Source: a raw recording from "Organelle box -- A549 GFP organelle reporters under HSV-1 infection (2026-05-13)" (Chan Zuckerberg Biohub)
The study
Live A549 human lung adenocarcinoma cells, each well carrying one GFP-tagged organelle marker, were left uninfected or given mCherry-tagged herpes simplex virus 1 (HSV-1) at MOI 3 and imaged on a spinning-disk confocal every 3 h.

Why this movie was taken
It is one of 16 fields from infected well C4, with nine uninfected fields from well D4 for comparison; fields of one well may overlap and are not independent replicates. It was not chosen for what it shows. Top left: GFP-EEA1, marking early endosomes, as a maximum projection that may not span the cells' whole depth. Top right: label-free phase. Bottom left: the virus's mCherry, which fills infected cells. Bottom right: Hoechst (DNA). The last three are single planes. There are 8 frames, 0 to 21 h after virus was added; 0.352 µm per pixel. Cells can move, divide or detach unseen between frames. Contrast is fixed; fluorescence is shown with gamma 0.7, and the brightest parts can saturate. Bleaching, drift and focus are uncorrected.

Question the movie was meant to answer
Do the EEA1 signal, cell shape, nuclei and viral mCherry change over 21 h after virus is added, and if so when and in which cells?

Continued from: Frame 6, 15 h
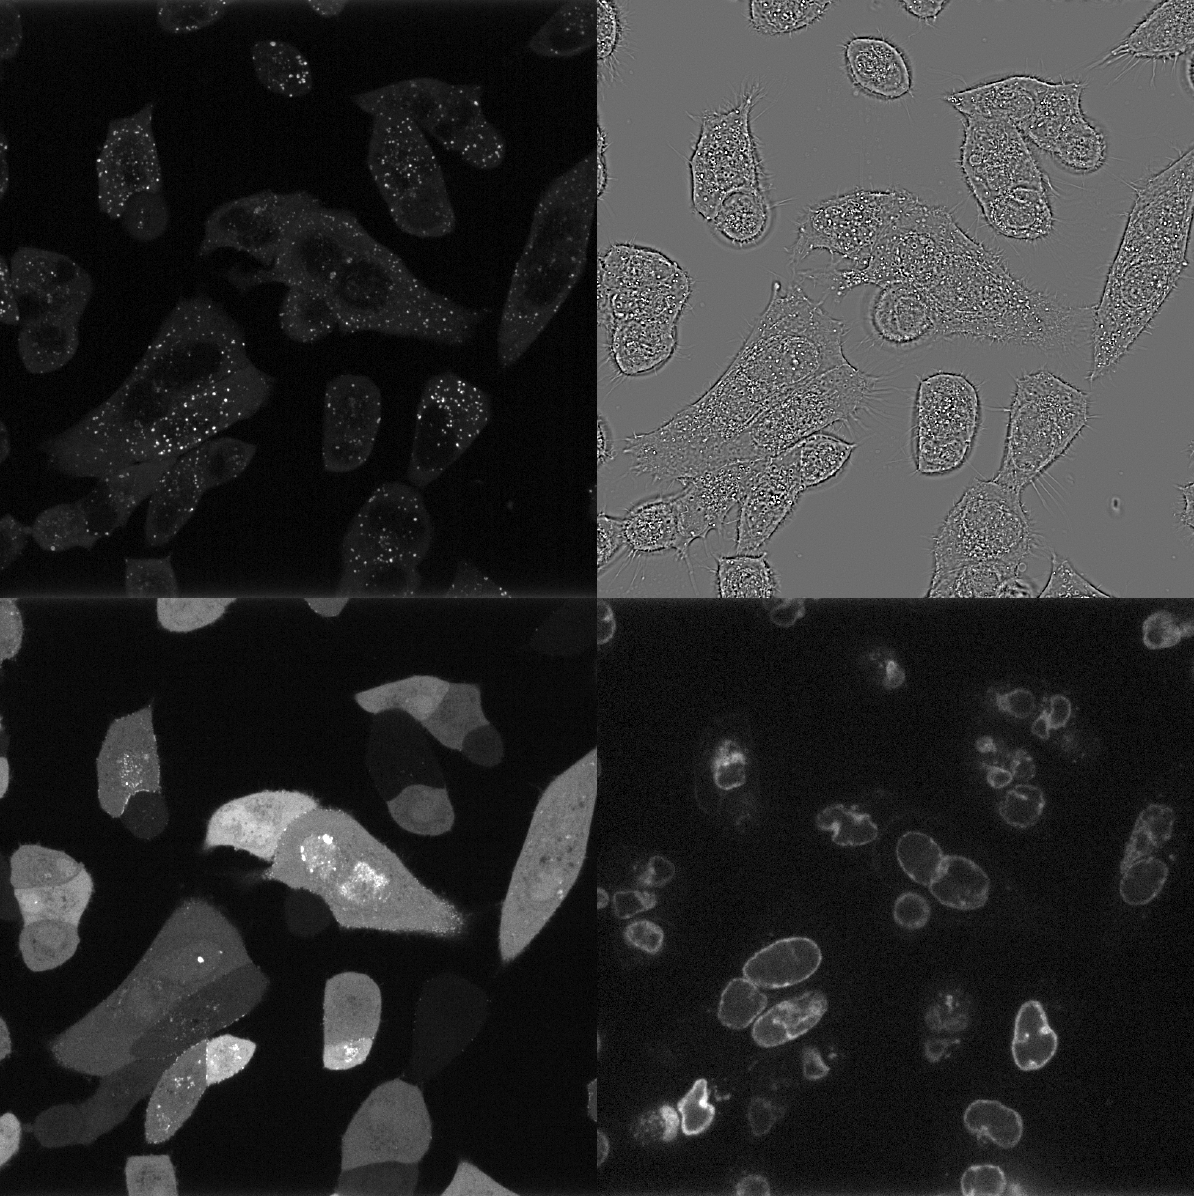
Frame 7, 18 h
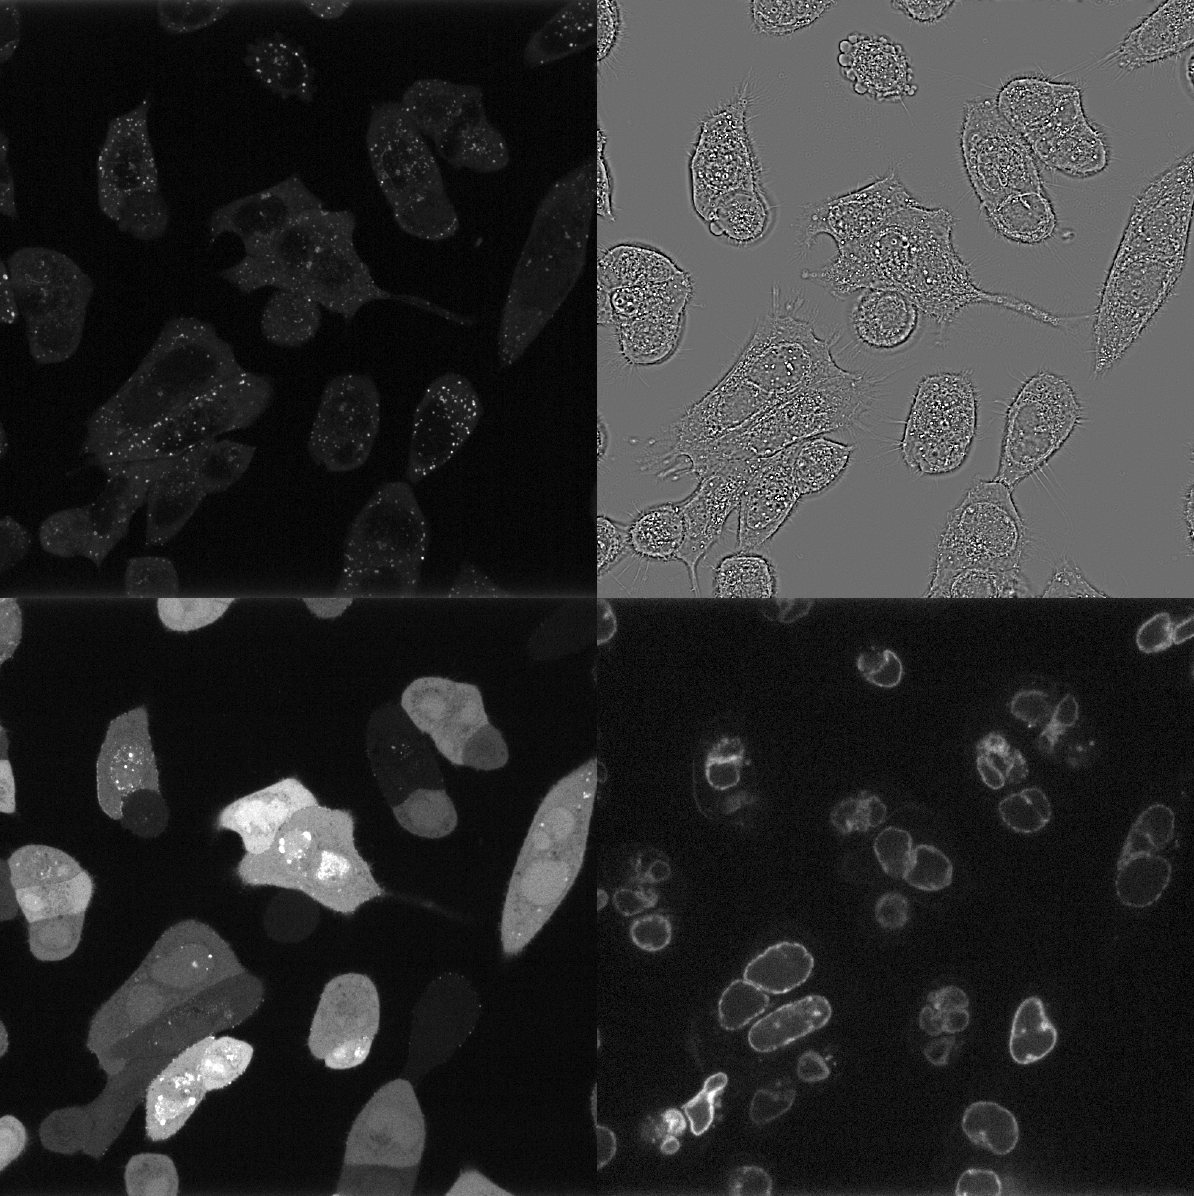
Late-starting infected cells are catching up with their neighbours. In the upper-right pair, the dimmer cell now matches the brighter one, two nuclei remain, and the mCherry step between them has faded. HSV-1 glycoproteins can fuse cells, but rapid expression in the later cell would look the same, so equal brightness does not show shared cytoplasm. In the small lower-left pair, the dimmer cell has brightened steeply and gained large foci, yet a step in diffuse mCherry still separates the two, although puncta no longer line most of their border. Sharp steps also persist elsewhere, including beside the central cell, so most infected neighbours remain separate.

Diffuse mCherry now exceeds cytoplasmic levels over nuclei in the right-hand spindle and lower-left spread cells, suggesting late nuclear accumulation of tagged protein. Foci also brighten over a nucleus in a dim upper-right cell, so they do not require bright diffuse reporter.

The central and lower-left cells retract further, and the mCherry-negative top cell blebs again. EEA1 puncta dim in several cells, including that one, so focus may contribute; uninfected fields keep theirs over the same hours, which makes general bleaching unlikely. Puncta remain conspicuous in the low-mCherry pear-shaped cell.

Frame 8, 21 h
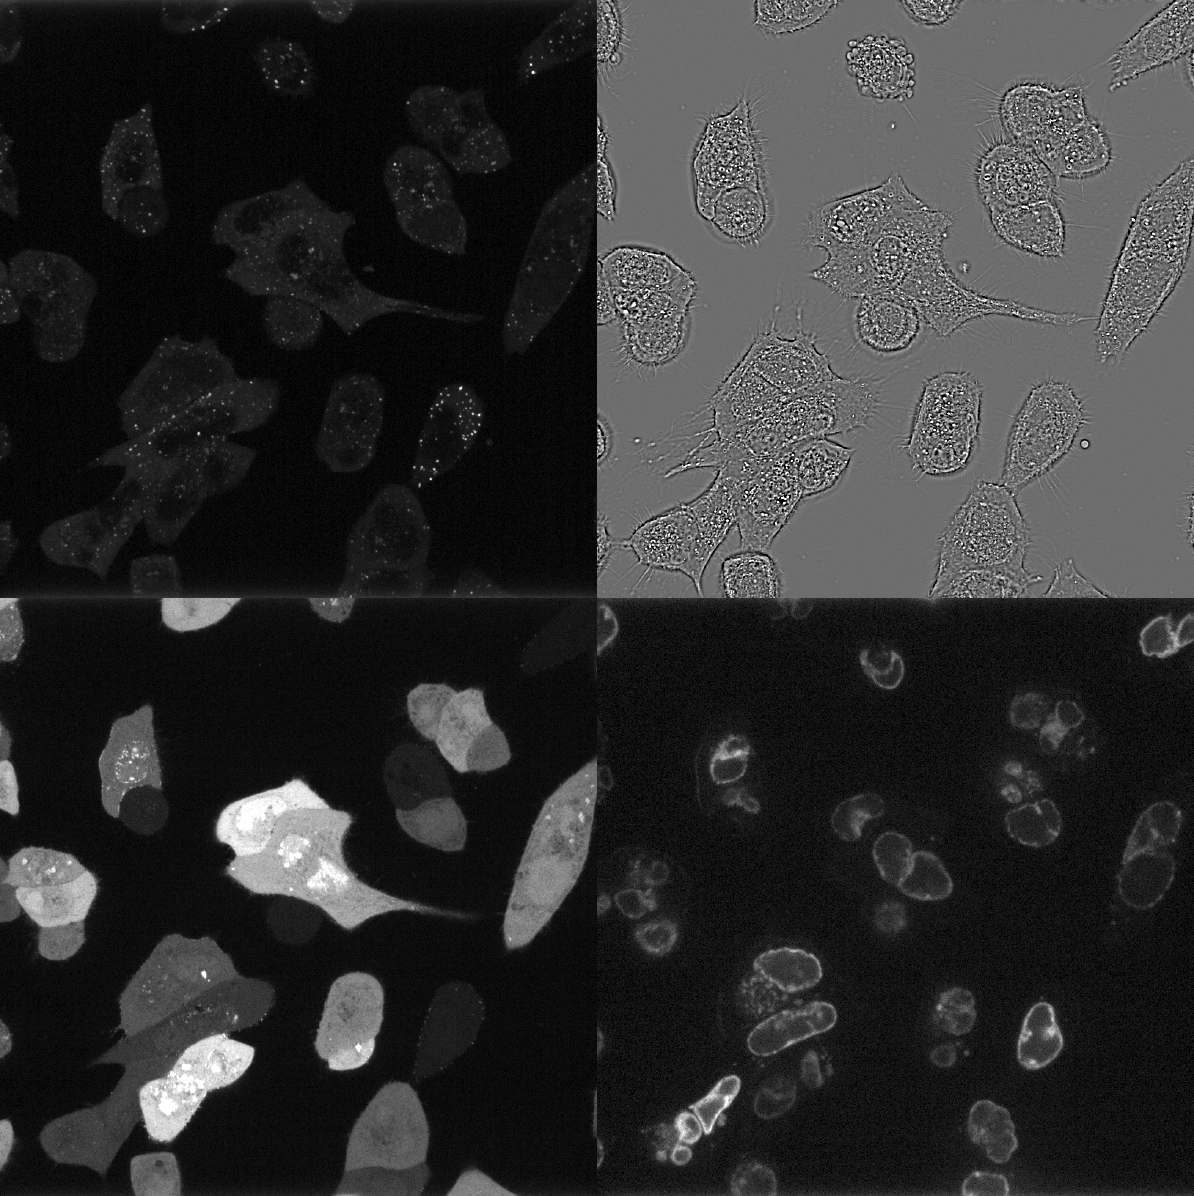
The late infected cells keep contracting, and one of them shows a changed nucleus. In the larger lower-left spread cell, one of two smoothly rimmed nuclei has become a speckled Hoechst cluster and its mCherry outline has gone, while the other keeps its rim. Nuclear rupture or chromatin fragmentation is plausible, but as the cell retracts, the plane may instead graze the nuclear surface. The dim upper-right cell also shrinks and its mCherry foci fade; its nucleus again appears as several small Hoechst bodies, as it did at 12 and 15 h, so a lobed nucleus crossing the plane explains this better than new fragmentation.

Granules persist over the upper-left polygonal cell's nucleus without clearly multiplying, and in the bright cell beside the central one the nuclear mCherry has condensed into a sharper mass, extending the recurring nuclear pattern.

Within the upper-right pair the two cells differ clearly in brightness again, with a sharp border between them, so their cytoplasms have stayed separate.

EEA1 puncta fade in the lower-left cells but persist in the pear-shaped cell and mCherry-negative blebbing cell, so endosome change remains uneven.

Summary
EEA1 tethers vesicles to early endosomes, and at 0 h it marked dispersed puncta in spread, cohesive A549 cells. The island opened from 3 h, with retraction and some rounding, when only four cells carried a trace of viral reporter. By 6 h mCherry clearly filled a subset of cells, about a third of the cell area, rising to about three quarters at 9 h and over nine tenths from 12 h, on unequal clocks that could reflect viral dose, cell state or secondary infection.

From 6 h, and widely by 12 h, Hoechst-stained chromatin became rimmed around dark interiors. In other work HSV-1 replication compartments push host chromatin outward (PMC6832731), which probably explains this. mCherry granules over nuclei coarsened into larger foci or masses between 6 and 15 h in the central pair, and similar structures arose in other cells. EEA1 puncta fell from about 70 to 23 per 1000 µm² of cell over 21 h, unevenly between cells. By 21 h some cells had retracted further and at least one nuclear profile looked speckled. Most cells remained attached, so infection reorganised these cells without widespread detachment.

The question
Yes, all four change. Retraction and a first trace of mCherry appear at 3 h, clear mCherry at 6 h, and chromatin rims in several cells at 6 h and most by 12–15 h. mCherry ranges from bright in the central group to faint in the pear-shaped cell and undetected in the top blebbing cell. EEA1 puncta dim in the spindle and central cells from 9 h and in the lower-left spread cells by 21 h, but stay bright and equally dense in the pear-shaped cell, so loss broadly accompanies infection while reporter level does not predict it cell by cell.

The uninfected well separates these changes from imaging effects. In three of its fields EEA1 puncta stay at about 70–80 per 1000 µm², cell cover rises and mCherry stays at background; in two more infected fields puncta fall as in this one and cover shrinks. Bleaching therefore cannot explain the EEA1 loss if both wells were imaged alike, and retraction is not normal culture behaviour. Rounding, focus and projection could still contribute, and with one well of each kind, well differences are not excluded. In fibroblasts, early endosomes cluster beside the nucleus and later disperse (PMC7948757); here the measured change is mainly fewer and dimmer puncta.

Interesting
1. Many nuclear mCherry granules give way to a few dominant foci in one central nucleus at 6–9 h; its neighbour's fine granules clump at 9–12 h and merge by 15 h, and puncta line some cell borders. These could be capsid assembly sites and virions, replication compartments, which also coalesce (PMC6832731), or aggregates, which badly placed capsid-protein tags can form (PMC3432071). The coarsening is clear; its identity is uncertain. Identify the tag, image in 3D every few minutes, and co-stain VP5 and ICP8.

2. The pear-shaped cell has rimmed chromatin by 9–12 h and definite mCherry from 9 h, but more than tenfold dimmer than the spindle cell's, and it keeps bright EEA1 puncta. Viral replication may outpace reporter expression, or stress may remodel chromatin. I am fairly confident in the mismatch. Stain ICP4 and ICP8, with and without a viral polymerase inhibitor.

3. The top cell never rises above background mCherry, yet it blebs at 6–12 h, smooths at 15 h and blebs again at 18–21 h. Reversible cortical contraction, perhaps during stalled infection, is one guess; its chromatin rim at 18–21 h is compatible with that, though some uninfected nuclei also look mildly rimmed late. I am confident in the changes, not the cause. Combine rapid imaging with ROCK inhibition, a caspase reporter and viral-genome FISH.

